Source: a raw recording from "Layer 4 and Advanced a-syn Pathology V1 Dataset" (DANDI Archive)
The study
Alpha-synuclein preformed fibrils, which seed Lewy-like aggregates, were injected into mouse primary visual cortex (V1). Neuronal calcium was then imaged in vivo, in layer 4 at 3-6 months and in a different mouse line at a later stage of pathology.

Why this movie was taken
It is one of many runs collected to follow V1 activity after injection. It shows live Scnn1a-Cre:GCaMP8s mouse 1004, 6 months after injection; the file does not say whether this mouse got fibrils or was a control. The run is labelled DG, read as drifting gratings; stimulus times are not stored. Two-photon GCaMP8s, mainly in layer 4 excitatory neurons, brightens when they fire and does not label aggregates. Left: fluorescence at fixed contrast. Right: dF/F of the same field against each pixel's 30th percentile, 0% (black) to +85% (white); fine speckle is noise and embossed edges are tissue motion. The clip is 150 frames, 0.4 s apart (59.6 s), from raw frames 569-1168 of 1500 (10 Hz), four averaged per frame, rigidly aligned and smoothed, so brief events are blurred. Scale not recorded; the picture may be rotated or mirrored. Not chosen for its content; it may be uneventful.

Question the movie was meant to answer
Which cells, if any, change in fluorescence during the run, when, and is any change shared between cells?

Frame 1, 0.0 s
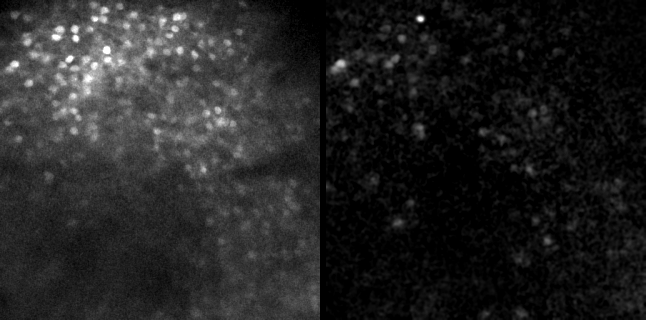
Excitatory neurons of layer 4, the main thalamic input layer of mouse V1, fill this field. In these cells thalamic and local excitation drives spikes, spikes open voltage-gated calcium channels, and the calcium that enters binds GCaMP8s and brightens it until pumps and buffers clear the load, typically within about a second. Drifting gratings normally recruit orientation-tuned subsets, so shared rises could reflect a common stimulus, recurrent wiring or a brain-state change. The study asks whether synuclein pathology alters this activity, but aggregates are not labelled and this mouse's treatment is unknown.

The population is now in a sparse state. Dozens of somata are packed into one part of the field, yet only a few stand clearly above their own baselines: one compact soma near the densely labelled edge is strongest, a small group at the adjacent margin is next, and scattered others are weakly raised. Many cells with bright resting fluorescence show little dF/F, so their brightness probably reflects indicator level, focus or steady calcium rather than a current burst. The poorly labelled region holds few visible somata, perhaps because of weak expression, depth or overlying vessels; it cannot be read as neuron loss. One frame cannot show whether the active cells rose together.

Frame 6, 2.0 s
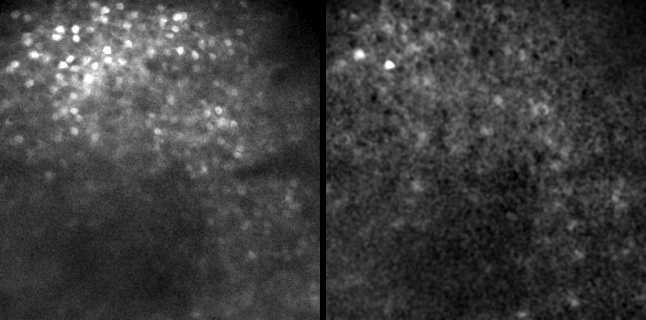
Layer 4 activity is handing over between individual neurons rather than rising as one burst. The strongest cell at the start loses about 40% of its excess fluorescence by 0.4 s and 80% by 0.8 s, and is at baseline by about 1.2 s, as expected when firing stops and calcium is cleared. As it fades, a soma in the dense cluster brightens by 0.4 s, and a near neighbour follows at 0.8–1.2 s, while a weak diffuse rise passes through the cluster. Both stay high through 2.0 s, longer than one brief GCaMP8s transient, so they probably keep firing. The group at the margin fades more slowly. Staggered onsets argue against a single synchronous event; shared tuning or local excitation could link the two sustained cells, but one overlap cannot show it.

At 2.0 s, after a lull at 1.6 s, a diffuse rise of about 25% abruptly spans much of the field. Many somata look dark within it because they rise slightly less (about 20%) than their surroundings, so it probably reflects neuropil, the dendrites and axons between them, driven by visual input or arousal. Because it fills only one frame so far, a focus shift or added background light remains possible.

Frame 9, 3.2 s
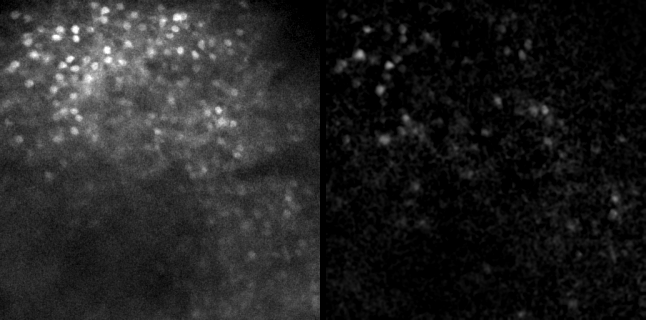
Layer 4 has gone through a shared wave of about a second, which leaves a subset of neurons active. The diffuse rise strengthens at 2.4 s, weakens by 2.8 s and is gone by 3.2 s, so it was not a one-frame artefact. Raw fluorescence rises by similar fractions in labelled tissue (about 28%) and sparse tissue (about 23%), whereas uniform stray light would give dim tissue the much larger fraction; the fainter dF/F there is partly display damping. Somata rise a little less than the tissue around them, unlike a simple change in overall brightness. Neuropil calcium, from many dendrites and axons excited together, is therefore more likely; in mouse V1 it is coherent over at least 200 µm (PMC5519560). An axial shift is not excluded.

Individual somata join during the wave: one near the sustained pair by 2.4 s, another below the pair at 2.8 s, and several toward the margin of the dense cluster. A local patch there peaks around 2.4–2.8 s, then dims to a few somata. The pair has weakened but remains raised at 3.2 s, alongside scattered distant cells. A grating onset or arousal could have provided the common drive, with tuning selecting the responders. The pair's earlier start suggests it had a separate trigger.

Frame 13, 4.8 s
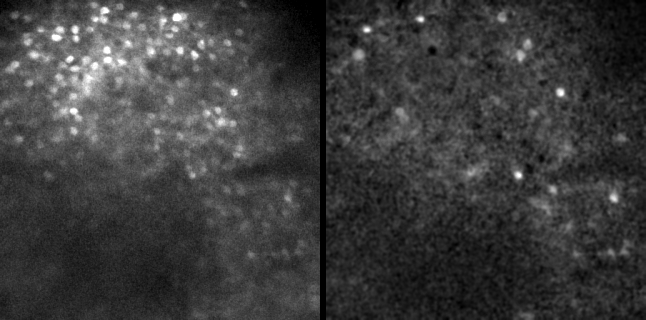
A second round of layer 4 recruitment is building, and it mixes new responders with cells that have already fired. Several cells in the dense cluster fade by 4.0 s, though one remains raised. The soma that joined near the sustained pair at 2.4 s had weakened by 3.2 s; it fires again at 3.6 s, peaks at 4.0 s and is still raised at 4.8 s. At 4.0 s three cells rise together near the margin of the labelled territory; two strengthen and hold through 4.8 s, probably by continued firing, while the third weakens. An adjacent pair joins at 4.4 s, when the soma that led at 0.0 s also switches back on. A distant cell in the sparser region brightens sharply at 4.8 s.

The diffuse signal returns faintly at 4.0 s and spreads by 4.8 s in labelled and sparse tissue alike, so many inputs and dendrites are probably active; somata that look dark against it rise too, only slightly less. Here the first somata lead the broad rise. A new grating selecting differently tuned cells would fit, as would arousal or recurrent excitation; without stimulus times these cannot be separated, and a focus shift could still add to the diffuse part.

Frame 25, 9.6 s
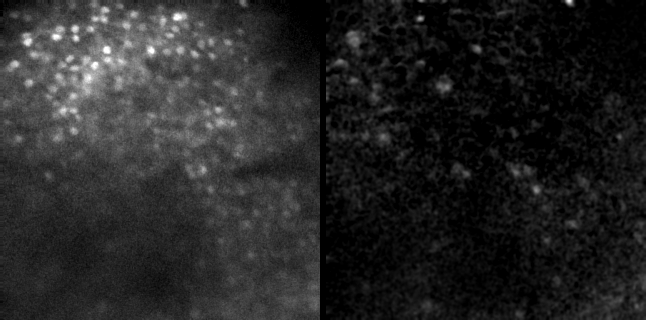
Layer 4 stays in a raised state for about four seconds, with a few neurons firing on while others take turns. The diffuse signal does not end: it stays 12–22% above baseline in the dense cluster to 8.8 s, with crests at 6.0, 6.8–7.2 and 8.4 s, so shared neuropil input is probably renewed repeatedly. The margin and distant cells strongest at 4.8 s fade by 5.6 s, as expected once firing slows. The soma that led at 0.0 s instead stays near the top of the dF/F scale to 9.2 s and then halves within 0.4 s, so it probably spiked repeatedly for about five seconds.

A soma at the edge of the field switches on at 6.0 s and stays high to 9.2–9.6 s. Another beyond the margin of the dense cluster is strongly raised at 6.0–7.2 s, and several margin neurons are active together by 7.2 s. Their overlap suggests shared input, but they peak and fade at different times. A compact patch in the dense cluster brightens at 8.0–8.8 s.

At 9.6 s dF/F falls across labelled and sparse regions to the level between earlier waves, so the neuropil input has probably ended. Embossed outlines around somata show that the tissue has also moved by about a fifth of a cell body since 8.0 s, so weak somatic changes are unreliable and silencing is not shown.

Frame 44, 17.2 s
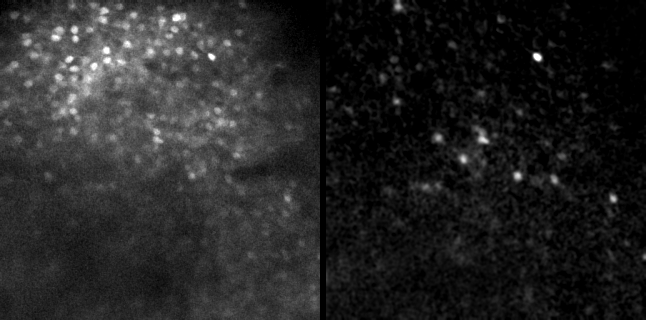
Layer 4 activity starts in the dense cluster and passes to neurons along its margin and beyond, while the tissue makes its largest movement. At 10.4 s one cluster soma abruptly becomes intensely active amid a local diffuse rise, probably neuropil calcium from shared excitation. At 10.8–12.8 s a neuron at the edge of the field lights up with branching processes, so calcium probably fills its dendrites as well as its soma; the soma fades slowly but is still raised at 17.2 s. Several cluster neighbours come up by 11.2–12.0 s. They and the first soma fade over the next seconds, far slower than calcium clearance after one burst, so firing probably tapers.

A soma at the cluster's far edge climbs from 10.8 s, is near its maximum by 12.4 s and is still bright at 17.2 s. At the margin, one neuron leads at 12.8–13.6 s and a close group strengthens by 14.8–15.6 s. A distant cell joins at 15.2 s, and two between them are clear by 17.2 s. This staggered recruitment fits overlapping tuned responses or local excitation better than one synchronous burst.

However, the tissue is displaced by up to nearly half a cell body at 10.4–12.8 s, and somata match their usual pattern worst at 11.2–12.4 s. A focus shift may therefore have brought some cluster cells and the processes into view. The later margin responses come after the movement subsides and are safer.

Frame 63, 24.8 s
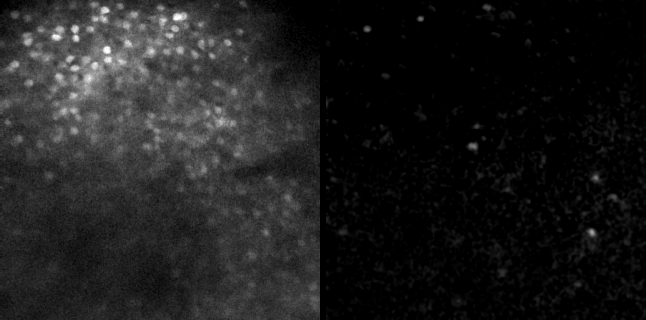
Layer 4 activity winds down along the margin of the dense cluster, and a small distant group switches on in its place. The soma at the cluster's far edge is at its maximum to 18.4 s, then declines slowly through 22 s and is gone by 24.8 s. The margin group fades together from 18.4 to 20.8 s, but one neighbour strengthens to a peak around 18.0–19.6 s and falls to about a third by 22.4 s. These separate declines fit cells tapering their firing independently, perhaps as tuned drive is withdrawn.

Diffuse rises of 10–20% come at 19.6, 21.2 and 24.0 s. The first brings few somata. At 21.2 s the rise is strongest in the sparser region, where several neurons come on together within 0.4 s; two remain raised at 24.8 s. At 24.0 s one soma in the dense cluster fires strongly and fades over about a second. The rises, probably neuropil calcium from shared input, thus sometimes coincide with selective recruitment, which common drive onto a few responsive cells would explain.

By 24.8 s the diffuse signal is back to baseline. Somata neither shift nor change their resting pattern, so the wave has probably simply ended; general silencing is not shown.

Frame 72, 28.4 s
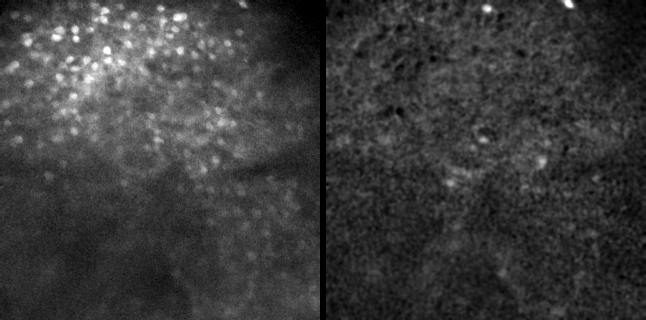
Layer 4 passes through another brief shared rise, from which one neuron at the dense cluster's margin emerges as the strongest responder. A cell already raised at 24.8 s is joined by its immediate neighbour by 25.6 s, as diffuse signal, probably neuropil calcium, spreads. The neighbour, which was also active in the margin group at 15–18 s, peaks at 26.0 s and fades slowly to 28.0 s, outlasting the diffuse rise, which is largely gone by 26.4 s; its firing therefore probably tapers rather than ending as one burst. The distant group adds several members at 25.6–26.0 s, then fades too. This overlap fits common input with unequal recruitment, through tuning or local connections.

At 28.4 s the diffuse signal abruptly returns, two somata at the field's edge brighten and others appear near the margin. The edge somata rise far more than their surroundings, so firing is likely, probably recruited by the same shared input. The tissue shifts by less than a tenth of a cell body between these frames, enough to leave the dark rim beside the fading neighbour and to make the weaker margin onsets uncertain.

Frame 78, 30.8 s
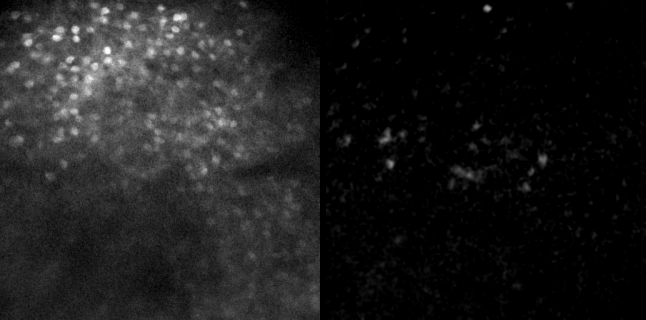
Layer 4 shifts activity to a pair of neighbouring sites at the dense cluster's lower margin while a few established responders persist. One soma switches on at 29.2 s, peaks at 29.6 s and fades by 30.8 s, a profile that fits a short run of spikes followed by calcium clearance. Just above it, a small group becomes clear at 30.0 s, after that peak, and stays raised. Shared tuning or local excitation could link the two, but their lag argues against one synchronous burst.

One edge soma stays strongly raised to 30.4 s, so its onset at 28.4 s probably began a longer run of firing; the other falls by about two-thirds by 29.2 s and partly returns at 29.6 s. A margin neuron and a blurred patch of several cells or processes also stay raised.

The diffuse signal falls by 29.2 s, returns around dark somata at 29.6 s and is gone by 30.8 s. The 29.6 s rise coincides with the peak of the lower-margin soma and the edge soma's return, so shared neuropil input may have helped drive them. Stretched dark somata at 29.6 s show slight movement, but the final fall is only a return to the level between waves.

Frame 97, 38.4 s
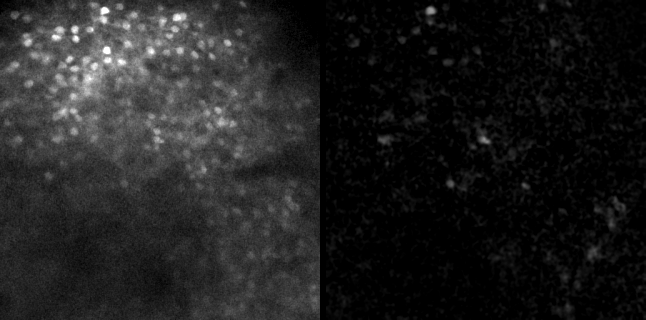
Layer 4 moves from the fading margin group to two strong responders in the dense cluster, then to a scattered new set. A diffuse rise at 32.0 s accompanies a few weak somata, but the margin group and edge soma lose most of their signal by 33.2 s, as expected when firing slows. One distant soma fires strongly by 34.4 s and fades through 36.0 s without comparable neighbours, so it was probably driven separately.

At 36.0 s diffuse signal, probably neuropil calcium, surrounds many dark cluster somata while two cells brighten sharply. Common drive with selective spiking would fit. One is nearly at baseline by 37.2 s, like a short burst; the other fades more slowly, probably through continued firing. By 38.4 s several margin somata and a patch in the sparser region are active.

Embossed cluster edges at 33.2–34.4 s indicate movement, so weak changes there are unreliable. The uneven field-wide drop at 37.2 s may include a focus shift, but the two intense, compact responses are hard to explain that way.

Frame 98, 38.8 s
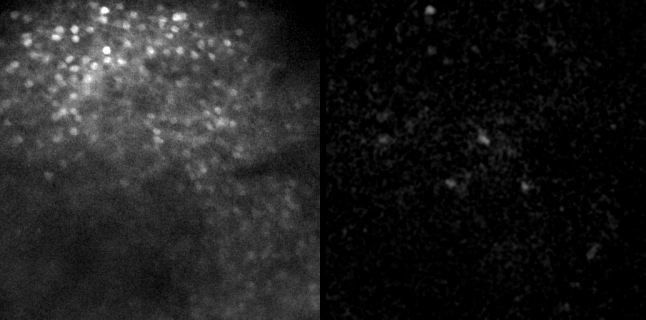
The scattered set of layer 4 neurons is already breaking up, with its members losing calcium at different rates. The patch in the sparser region fades most: its upper group is almost at baseline within 0.4 s, while a neighbouring site below stays weakly raised. A drop this fast fits a brief burst ending, with GCaMP8s following calcium clearance. Several weakly raised somata in the dense cluster also dim, and the edge soma loses part of its signal.

Two margin somata barely fade, so they probably received further spikes or started from a larger calcium load. Overlapping activity followed by unequal decay fits a shared input that drives each cell for a different time, though the onsets do not prove a common trigger.

No strong new responder appears. Faint diffuse signal rises around the margin as the sparser region darkens, so a small focus shift or tilt could exaggerate the local loss.

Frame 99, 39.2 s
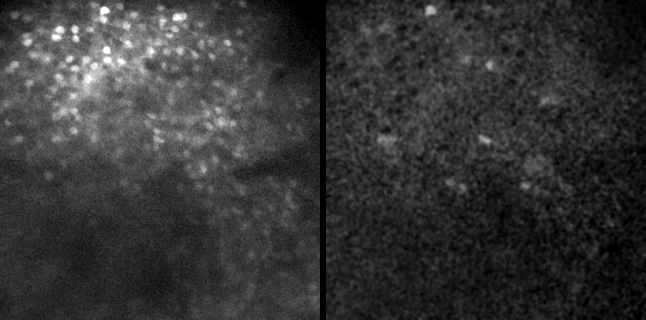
Layer 4 enters another broad rise, with little matching recruitment of cell bodies. Diffuse signal returns across most of the field within 0.4 s, adding about 19% to raw fluorescence in both the dense cluster and the poorly labelled region and less in the sparse territory beside it. As in earlier waves, neuropil calcium from shared excitation is probable. Somata that look dark also rise, by about 14%, which neuropil light mixed into them could explain, so most show no clear firing of their own.

One compact soma in the cluster switches on as the rise arrives, with a faint neighbour, so common drive may have pushed these few cells to fire. The edge soma stays raised, and a blurred patch of cells or processes appears beside a persistent margin soma. The patch in the sparser region is now lost in the background, consistent with its burst ending.

The cell bodies keep their positions and resting pattern, so lateral movement contributes little here, although a small axial shift could still inflate the weaker changes.

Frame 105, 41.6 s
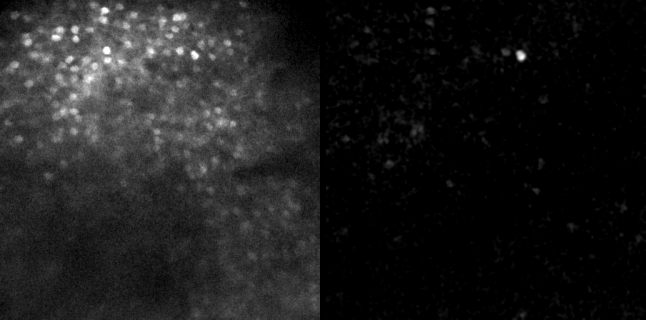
Layer 4 narrows from a broad rise to strong activity in one neuron. Diffuse signal, probably neuropil calcium, wanes from 39.6 s and is largely gone by 40.4 s. Two cluster somata brighten at 39.6 s and dim at 40.0 s, like short bursts, while the margin and edge somata decay over one to two seconds. The compact soma that came on at 39.2 s loses about 40% by 39.6 s and most of its signal by 40.0–40.4 s, so it fired briefly and then cleared its calcium.

At 40.0 s another cluster soma and its neighbour become clear. The neighbour soon weakens, but the first climbs to a strong peak by 41.2 s and holds through 41.6 s. GCaMP8 sensors rise within milliseconds of a spike (PMC10060165), so repeated or accelerating spiking probably builds its calcium. It strengthens as the population quiets, which favours cell-specific drive such as tuning or local input over a shared wave.

The field-wide fall returns the tissue to its level between waves without any change in the pattern of somata, and this cell's compact rise is also clear in raw fluorescence, so the response is probably real.

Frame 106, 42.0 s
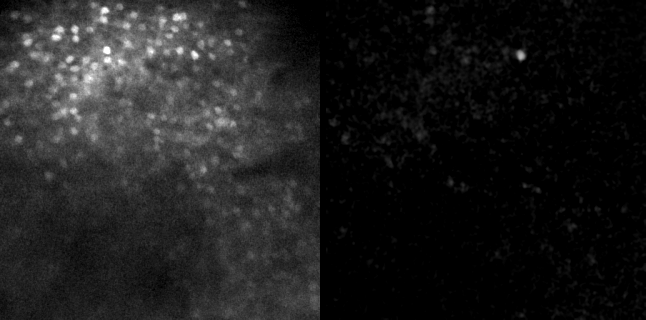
Layer 4's one dominant neuron has passed its peak, and no other cell body takes over. Its dF/F falls by roughly a quarter to a third in 0.4 s but stays far above every other soma. Its spiking has therefore probably slowed or just stopped, leaving pumps and buffers to work down a large calcium load; one interval cannot tell these apart. Its immediate neighbour, already weak, is now almost lost in the background. The two came on together at about 40.0 s but separated in strength and duration, so any shared input drove them very unequally.

Elsewhere, a weak soma at the cluster's lower edge dims, and faint diffuse signal spreads through the cluster. This could be the start of another neuropil rise, but it is close to the noise. The dominant cell keeps its compact shape, so its decline is more likely calcium clearance than movement, though a slight focus change could contribute.

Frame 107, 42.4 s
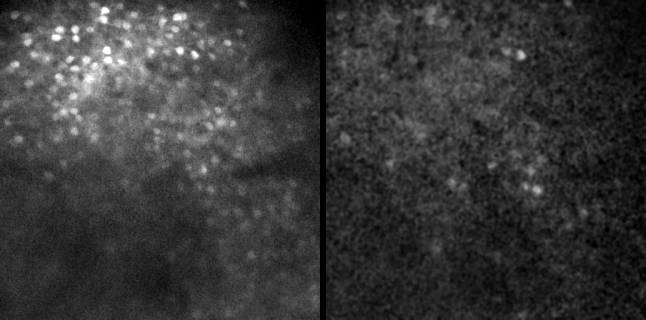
Layer 4 enters another broad shared rise, and a few cell bodies now join as the dominant neuron keeps winding down. Within 0.4 s diffuse signal spreads over the whole field, adding about 22% to raw fluorescence in the dense cluster and the poorly labelled region alike, and less in the sparse territory beside it. As before, neuropil calcium from common visual or arousal-linked input is the likeliest source, because somata rise less than the tissue around them and the added light scales with labelling.

A close pair at the margin brightens most, with weaker neighbours just above it, and a fainter pair along the lower margin also strengthens. Most cluster somata gain only what the diffuse light adds, so the input probably recruits few of them clearly.

The dominant neuron stands out slightly less above its surroundings, consistent with continuing calcium clearance. Its neighbour, nearly lost at 42.0 s, is clear again, probably from renewed spiking. The somata keep their positions and resting pattern, so movement contributes little, though a slight axial shift could inflate the weaker rises.

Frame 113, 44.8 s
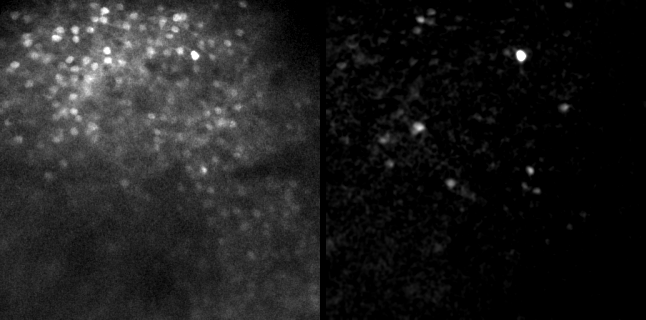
Layer 4's dominant neuron begins a second, stronger bout, and a few scattered cells join over the next two seconds. Its signal rebounds to the top of the dF/F scale by 42.8 s and stays there to 44.8 s. This is much longer than one GCaMP8s transient, so it probably spikes repeatedly after a pause at 42.0–42.4 s. The surge comes as the diffuse signal wanes and its neighbour stays weak, favouring cell-specific drive such as tuning or local input.

The margin pair fades gradually while the soma just above it strengthens. A soma at the cluster's lower edge brightens weakly at 42.8 s and then fades. At 44.4 s a brief diffuse rise, probably neuropil calcium, coincides with its second and stronger rise, which climbs further by 44.8 s, when a soma beyond the margin also becomes clear. Shared input could have triggered both. An upper-edge cell, the one that led at 0.0 s, peaks at 44.4 s and fades.

The abrupt field-wide fall at 44.8 s returns labelled and sparse tissue to the level between waves, as expected when the shared input ends, and these compact rises persist through it.

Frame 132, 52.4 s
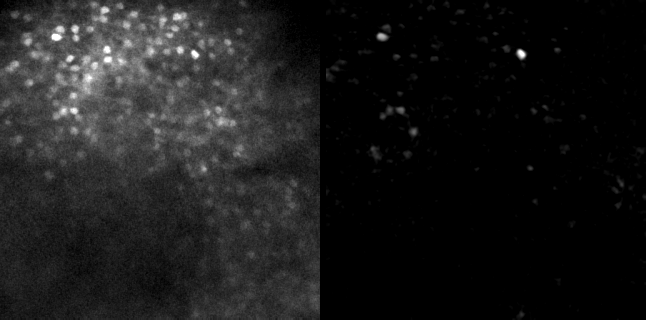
Layer 4 adds a second persistent responder in the dense cluster, while the dominant neuron stays active for about 12 s in all. The dominant cell dims to about 55% dF/F at 49.2–50.0 s and is back at the top of the scale by 51.6 s, so its spiking probably slows and resumes; cell-specific drive remains more likely than any one shared wave. The lower-edge soma and the cell beyond the margin fade over two to four seconds, suggesting tapering firing.

The new responder, an upper cluster soma, is at full strength by 48.0 s, dips at 50.0 s and is high again at 50.8–51.6 s. A second cluster soma is also raised by 48.0 s, and its neighbour matches it by 50.8–51.2 s. At 50.8 s a diffuse rise of about 20%, probably neuropil calcium, coincides with abrupt firing in a lower-margin soma and another in the upper cluster, and a margin cell returns. All three weaken over the next second, which fits one shared input briefly recruiting a few cells.

Embossing at 47.2 s comes from a shift of well under a cell body. By 52.4 s the field is back to its level between waves with the somata in place, but the weak new somata in the sparser region remain uncertain.

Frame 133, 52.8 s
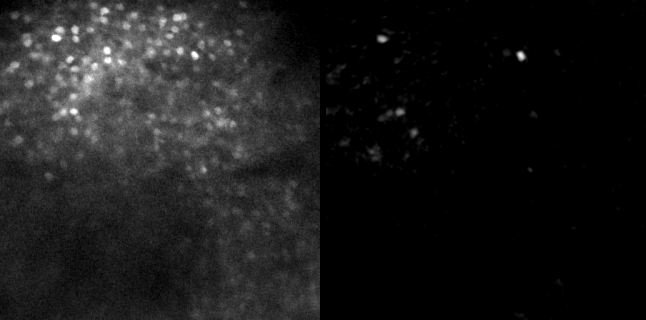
Layer 4 keeps its few strong responders, and little else changes that can be read as spiking. The strongest cluster soma stays high, only slightly reduced, so it probably continues to spike, or its calcium load has barely begun to clear. The other bright cluster soma dims by a similar small fraction, so neither has clearly stopped firing. The neighbouring group lower in the cluster and the blurred patch below it remain raised with little change, so this shared activity has not yet ended.

The weak somata in the sparser region almost vanish, and faint, irregular patches appear near the cluster's side edge. These patches lack compact soma shapes. Somata across the cluster appear shifted together by about a tenth of a cell diameter, which is enough to create weak rims, while their resting pattern is otherwise unchanged. This supports treating the weak somata seen at 52.4 s as uncertain; neither their loss nor the new patches clearly shows a change in firing.

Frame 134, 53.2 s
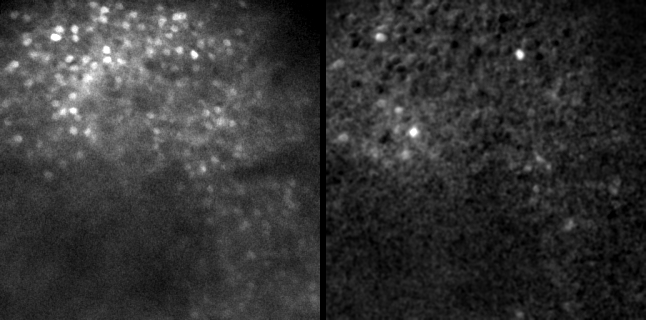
Layer 4 enters another broad rise, and one soma in the lower part of the dense cluster fires strongly within it. That cell was only moderately raised at 52.8 s, but within 0.4 s it reaches the top of the dF/F scale and also brightens in raw fluorescence, so a fresh run of spikes is probable. A weaker soma just below it strengthens too, and faint sites appear beyond the margin, as if shared input recruits a few cells unequally.

The dominant neuron stays high and the upper cluster responder persists, while the group above the newly active soma stands out slightly less from the rising background. Its firing has at least not increased with its neighbour's, so these nearby cells probably do not follow one drive.

Raw fluorescence rises by about 18% in the dense cluster and 16% in the poorly labelled region, and somata that look dark rise somewhat less than their surroundings. Neuropil calcium fits this, with some of its light mixed into the cell bodies. The cluster appears shifted by less than a tenth of a cell body, so lateral movement can account for rims and weak onsets but not for the strong response; a small axial shift is not excluded.

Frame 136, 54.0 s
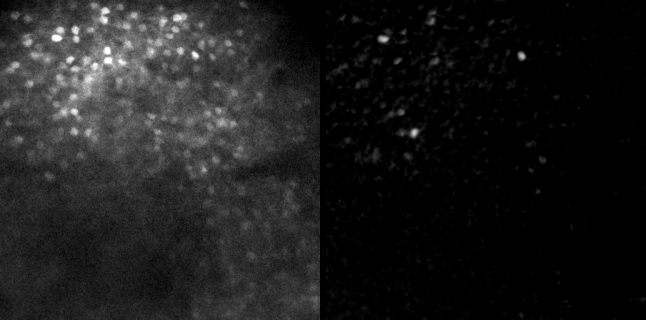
Layer 4's broad rise collapses within 0.8 s, leaving three strongly active cluster neurons. The lower soma that fired at 53.2 s is still intense at 53.6 s, then clearly dims by 54.0 s in both dF/F and raw fluorescence. A short run of spikes followed by pumps and buffers clearing the calcium would fit, with its slower fall outlasting the diffuse signal. The weaker soma below it and the group above fade too, though traces remain. The dominant neuron loses only about a tenth of its raw excess over its surroundings, against about a quarter for the lower soma, so its firing has probably slowed rather than stopped. The upper cluster responder stays bright in dF/F, though its raw signal is too near saturation to time its fall.

Neuropil calcium is probably subsiding as shared input ends: dF/F falls to its usual level between waves in labelled and poorly labelled tissue alike. Embossed edges at 53.6 s and a small common shift by 54.0 s amount to less than a tenth of a cell body, enough to produce weak rims. The loss of faint distant sites is therefore not clear evidence of silencing, and the new weak patches in the cluster are not convincing onsets.

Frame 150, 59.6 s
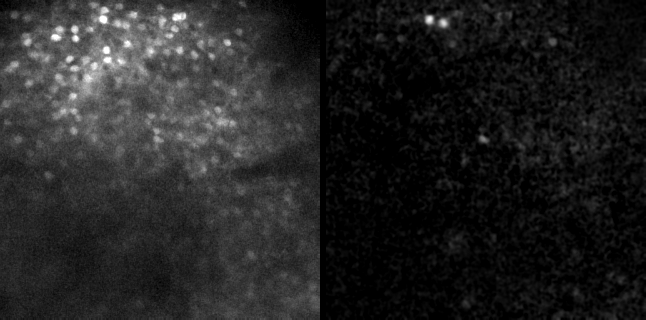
Layer 4 ends its long dominant episode and hands activity first to a margin neuron, then to a neighbouring pair in the upper dense cluster. All three strong responders fade by 54.8 s. The dominant cell declines over about three seconds and is near baseline by 56.8 s, after about 15 s of activity; this is slower than indicator clearance alone, so its spiking probably tapered.

At 56.0 s diffuse signal, probably neuropil calcium, rises modestly in the dense cluster as one margin soma peaks, with a weaker neighbour and an upper-edge cell. Shared input could select these few. The margin soma outlasts the wave, dimming but still visible at 59.6 s, so its firing probably tapers.

One member of the later pair is raised at 56.4–56.8 s and lost at 57.6 s. Both rise together at 58.0 s, are intense by 58.4–58.8 s and slightly dimmer at 59.6 s. Their joint rise fits shared tuning or local excitation, with little other recruitment.

The field-wide fall at 56.8–57.6 s reaches the lowest level of the clip without displacing the somata, so a slow loss of background may add to the end of the wave. The pair's rise is not explained by this, because it is compact and also clear in raw fluorescence.

